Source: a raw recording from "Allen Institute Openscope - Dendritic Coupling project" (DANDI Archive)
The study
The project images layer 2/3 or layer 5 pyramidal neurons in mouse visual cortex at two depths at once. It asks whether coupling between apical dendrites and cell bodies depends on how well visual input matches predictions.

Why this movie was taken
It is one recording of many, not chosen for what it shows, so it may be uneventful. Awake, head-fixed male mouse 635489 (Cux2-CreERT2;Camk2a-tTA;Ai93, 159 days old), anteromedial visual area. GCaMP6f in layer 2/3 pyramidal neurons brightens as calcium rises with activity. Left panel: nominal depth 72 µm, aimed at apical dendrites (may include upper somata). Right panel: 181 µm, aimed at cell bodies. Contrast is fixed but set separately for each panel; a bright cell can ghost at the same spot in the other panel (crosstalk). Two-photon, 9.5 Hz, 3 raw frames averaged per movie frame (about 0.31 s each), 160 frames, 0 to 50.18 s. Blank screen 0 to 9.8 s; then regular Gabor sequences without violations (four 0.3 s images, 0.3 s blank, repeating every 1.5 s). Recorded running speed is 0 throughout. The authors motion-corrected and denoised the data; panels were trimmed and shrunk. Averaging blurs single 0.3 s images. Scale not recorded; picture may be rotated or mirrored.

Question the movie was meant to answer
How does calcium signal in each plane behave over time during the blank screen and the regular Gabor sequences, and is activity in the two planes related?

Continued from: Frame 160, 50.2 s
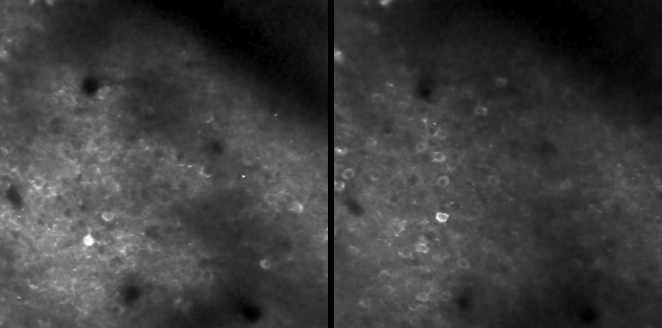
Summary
Layer 2/3 pyramidal neurons spike when basal and apical inputs combine; spikes and dendritic events admit calcium, which GCaMP6f reports. Activity here was sparse, and most somata stayed near baseline. Under the blank screen, a deep edge neuron and its process lit at 1.6 s. At 3.2 s a deep soma, nearby beaded dendrites and a shallow branched dendrite brightened together. During Gabor sequences this "paired" neuron burst strongly again near 15.1, 17.0, 21.5, 24.3, 29.7 and 34.1 s, each time with the shallow dendrite. Two weaker somatic events, at 8.8 to 9.2 and 37.9 to 38.2 s, barely lit the dendrites. The edge neuron was active near 12.3, 17.7 to 18.6, 28.4, 34.7 to 35.0 and 37.2 to 37.6 s and weakly at 40.4 s; a second edge structure fired separately, for example at 24.6 to 25.6 s. After bursts, the paired neuron's dendrites lost half their signal in about 0.3 to 0.9 s and its soma in about 1 to 2 s, probably because dendrites have more membrane per volume for extrusion. Other cells fired briefly, including two upper somata at 37.9 to 38.2 s and a deep soma at 50.2 s.

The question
The movie answers it partly. Calcium events are brief, sparse and confined to a few cells in both planes. They occur without images (1.6, 3.2, 7.6 s), and no population response marks Gabor onset (9.8 to 11.0 s). Over the 27 sequences neither plane's average signal follows the 1.5 s cycle, and the paired neuron's bursts start at varied moments and skip most sequences. A repeated response of about 10% would have shown in the quiet somata tested; in the bursting cell a response below roughly 40% could be missed. The planes are related for at least one set of structures: the shallow dendrite and deep soma rose together in all seven strong bursts. Crosstalk cannot explain this, because ghosts of other deep cells reach about 0.2 to 0.4 of their source, while the shallow dendrite changes more than the deep tissue beneath it. One arbor or co-active cells remain possible, as continuity is unproven. An offset pair beside a vessel rose together at 21.5 and 48.6 s. Many shallow events lacked deep partners. Without violations, prediction dependence is untested.

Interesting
1. In the paired neuron's bursts, dendrites usually came nearer their peak than the soma in the first bright frames (for example 16.7 and 33.8 s). Deep dendrites led as much as the shallow one, which favours faster kinetics in thin branches, as reported for layer 5 neurons (PMC6974354), over tuft initiation. Confidence is moderate. Tracing the arbor in a z-stack, faster imaging of both compartments and silencing tuft input would test this.

2. Weak somatic events barely lit the shallow dendrite, whereas strong bursts always did. Few spikes may fail to invade the branches, as for about 40% of somatic events in layer 5 neurons (PMC6974354). Only two weak events were seen, so confidence is low. Cell-attached recording would count the spikes.

3. One shallow soma looks filled rather than ring-shaped and stays very bright throughout, with one clear brief rise at 4.7 s. It may be overexpressing or stressed yet still active. Confidence is moderate for abnormal loading, low for stress; saturation limits the reading. Lower-gain imaging, repeat sessions and histology for nuclear GCaMP would test it.

